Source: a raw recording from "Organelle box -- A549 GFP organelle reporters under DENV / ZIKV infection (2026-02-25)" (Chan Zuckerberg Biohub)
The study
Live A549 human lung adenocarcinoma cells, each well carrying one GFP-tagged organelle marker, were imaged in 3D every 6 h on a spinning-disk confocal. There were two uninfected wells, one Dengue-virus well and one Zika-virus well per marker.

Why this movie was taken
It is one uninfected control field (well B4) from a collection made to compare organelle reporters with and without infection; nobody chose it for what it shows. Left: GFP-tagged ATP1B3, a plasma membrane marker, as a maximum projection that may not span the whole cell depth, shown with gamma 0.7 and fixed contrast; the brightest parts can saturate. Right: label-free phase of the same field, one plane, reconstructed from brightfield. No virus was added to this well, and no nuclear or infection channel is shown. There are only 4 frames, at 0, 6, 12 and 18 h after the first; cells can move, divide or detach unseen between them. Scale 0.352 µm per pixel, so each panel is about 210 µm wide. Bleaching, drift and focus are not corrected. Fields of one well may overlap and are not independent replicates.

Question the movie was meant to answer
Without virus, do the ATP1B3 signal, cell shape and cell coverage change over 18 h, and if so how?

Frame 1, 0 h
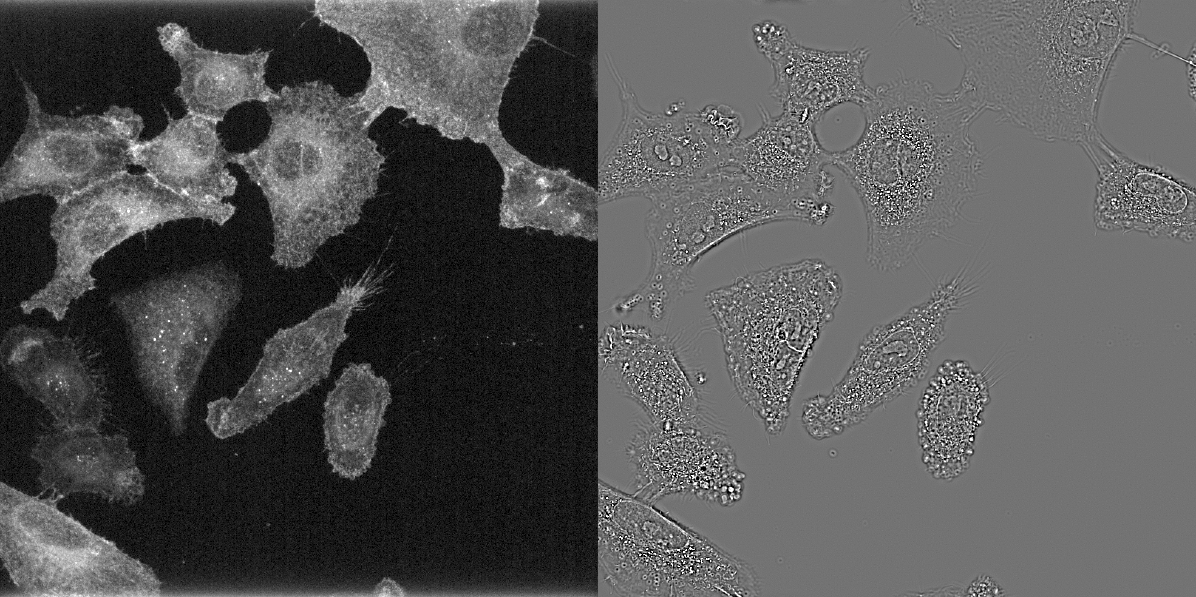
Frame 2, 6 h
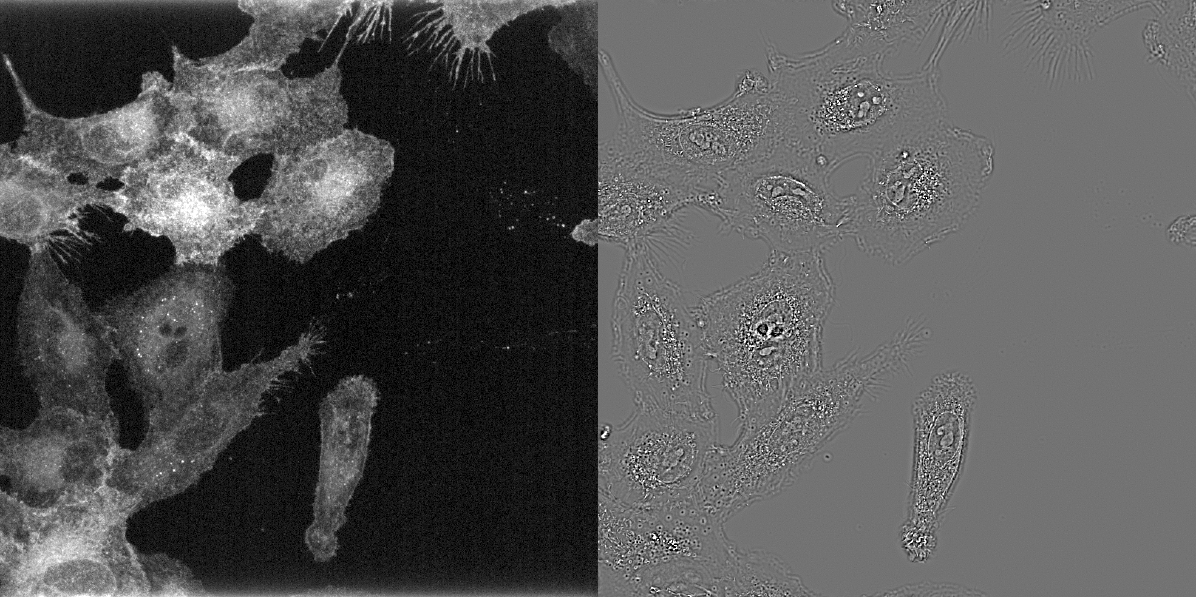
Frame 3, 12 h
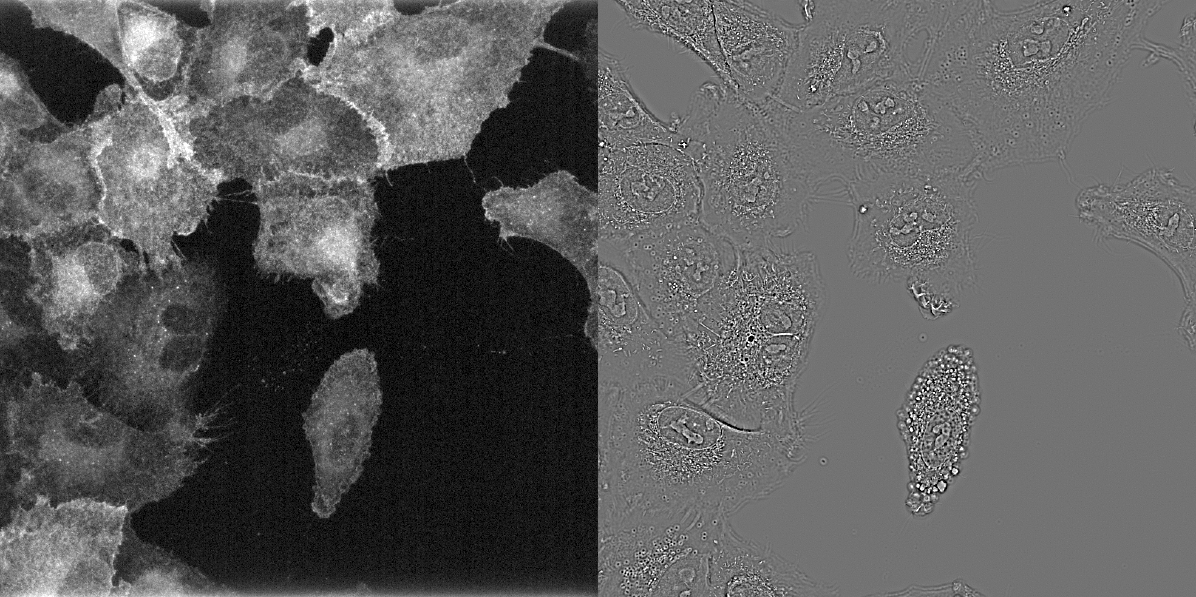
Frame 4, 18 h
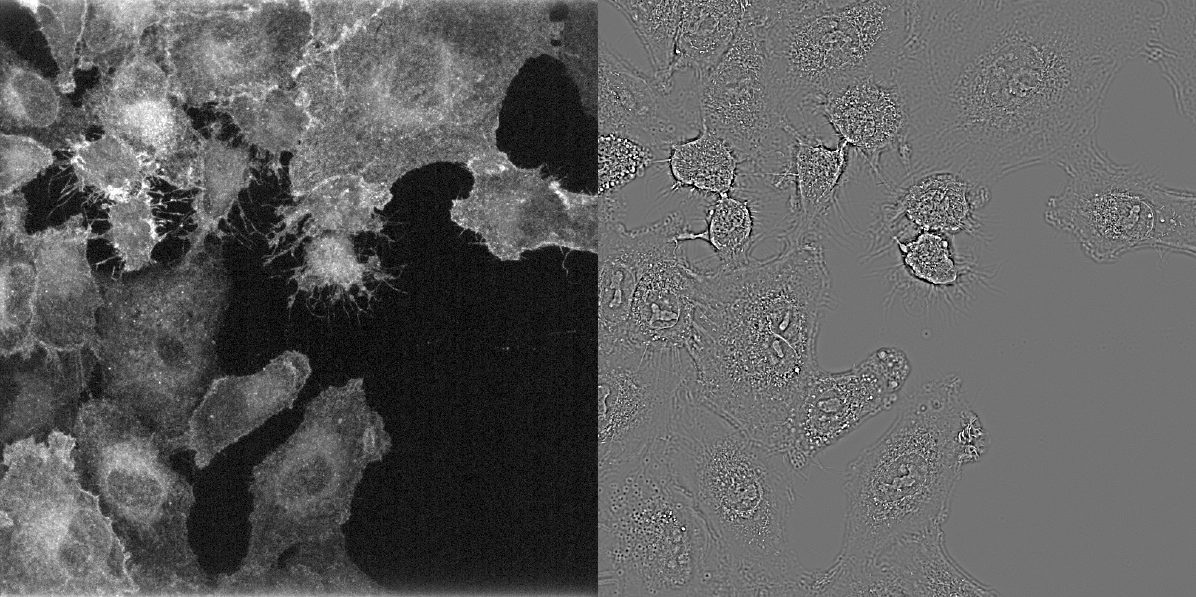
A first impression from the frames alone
A sharp ATP1B3 line divides the nuclear shadow of one spread cell. The frames show a dark nuclear area at 0 h split by a thin, straight, bright ATP1B3 line into two side-by-side halves. The notes do not describe it. It could be a deep nuclear-envelope fold carrying tagged protein in ER-continuous membrane, two tightly apposed nuclei, a fold of surface membrane above the nucleus, or a boundary between two overlapping cells. The projection cannot tell surface from internal membrane. The line is not evident in the likely successor at 6 h, so it may be transient.

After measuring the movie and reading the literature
A bright seam splits one cell's nuclear shadow
In one uninfected lung cancer cell, at one time point, a thin line of the tagged membrane protein crosses the dark area over the nucleus and matches a line in the label-free image, probably because the nucleus is deeply creased or is really two nuclei pressed together, though neither was tested.

The tests that would decide the cause, a z-stack, a DNA or lamin stain and a surface-only label, could not be run. What follows concerns 1 cell in 1 of 4 frames.

The first reader saw a real feature. At 0 h a well-spread uninfected A549 cell has a dark nuclear shadow divided into two unequal halves by a thin vertical ATP1B3 line about 12 µm long and 0.84 µm wide. Its grey level is near 159 against about 100 on both sides. Being exactly vertical, it could be a camera column, but the same pixels give an excess of 50 here and at most 14.9 in 23 other frames. Column residuals are slightly raised in a few frames, far too little to make the line. The separate phase panel has a structure about 2 pixels away: score 60.3 against 33.4 elsewhere in that nucleus, reached by 6 of 960 random places of similar texture.

The line fades at the edges of the nuclear shadow and is not continuous through the cell, which argues against a border between two cells, although weak bars lie in the same columns near the upper cell edge. It is slightly brighter than perinuclear cytoplasm (0.47 against 0.40-0.44) and lies between the rim values of the two halves. A narrow cleft with ordinary cytoplasm and ER or envelope membrane would suffice. Granules seem to enter a notch at the lower end. I infer a cleft between nuclear compartments at about 70%, with one grooved nucleus only weakly preferred to two apposed nuclei.

The maximum projection could itself have produced the appearance: a surface fold above or below the nucleus would be drawn over the shadow in the same way. The phase match lowers this to about 15%, but does not exclude it, since the depth of the phase plane is unknown.

Transience is not supported. The likely successor at 6 h has a small, partly hidden shadow and by 12 h it is hardly visible, so absence is uninformative.

Of the 50 best detector candidates in six movies only the target was a line across one cell's nuclear shadow; 0 of 5 other movies gave a clear match, and two look-alikes were partial. The detector was tuned on the target, so no rate or condition effect follows.

The record has no paper. The nearest opened paper reports grooves in 47-59% of cultured mouse fibroblasts. All that is left as new is one possible groove marked by ATP1B3-GFP in an A549 cell.

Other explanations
1) Fold or ridge of surface membrane above or below the nucleus, about 15%. For: surface marker; a maximum projection would place such a fold over the nucleus and give just this line; the line is slightly brighter than perinuclear cytoplasm (0.47 against 0.40-0.44). Against: stops near the shadow's edges; phase structure beside it. Not excluded without z. 2) Border between two overlapping or recently divided cells, about 6%. For: such borders lie between adjacent nuclei here (other2 f3), and weak bars occur in the same columns near the cell's upper edge. Against: no continuous line through the cell (y about 85-268) and one outer outline. 3) Cytoskeletal or ER strand over or under the nucleus without a cleft, about 7%. Against: phase notch, seen by eye only. 4) Camera column, stitching or noise, about 2%. For: exactly vertical, column residual slightly raised in a few frames. Against: 50 against at most 14.9 in 23 other frames at the same pixels, and the phase match.

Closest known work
Nearest opened: PMC7590159 (passages read): nuclear grooves in 47-59% of 288 mouse 3T3 cells depending on substrate, aligned with vimentin. Same: linear grooves across nuclei of cultured cells without disease or virus. Differs: DAPI-stained mouse fibroblasts, vimentin rather than ATP1B3. Left as new: only that an ATP1B3-GFP line may outline such a groove in one A549 cell. PMC9243388 (passages read): review separating nuclear folds (surface clefts) from double-membrane tubular invaginations; same class of structure, no ATP1B3 in the passages read. PMC6199859 (passages read): polynucleated A549 cells as a significant fraction after staurosporine but not in untreated cultures; this counts against the two-nuclei reading. Abstracts only: PMC11647624, vimentin at concavities of dysmorphic nuclei in MDA-MB-231 cells; PMC7073107 and PMC8192048, Na,K-ATPase beta subunit matures in the ER and can be retained there, a plausible source of internal signal.

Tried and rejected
Column or stitching artefact: tested at the same pixels in 23 other frames and rejected as the main cause. Two looser line detectors returned mainly cell borders and give no frequency. The plain bar test was not distinctive (about 99th percentile). My first phase test used one sign and one offset and was chosen after seeing the image; the two-sided repeat with random positions still favoured a match, but less strongly within the nucleus (60.3 against 33.4). Shadow area by threshold merged with the cell edge and was not used. Following the cell: successor inferred only; the 6 h shadow is smaller and partly covered by bright signal and at 12 h it is hardly visible, so absence does not show transience. The same pixels at 6 h give an excess of 11.3, but the cell has moved, so this is not evidence for persistence.

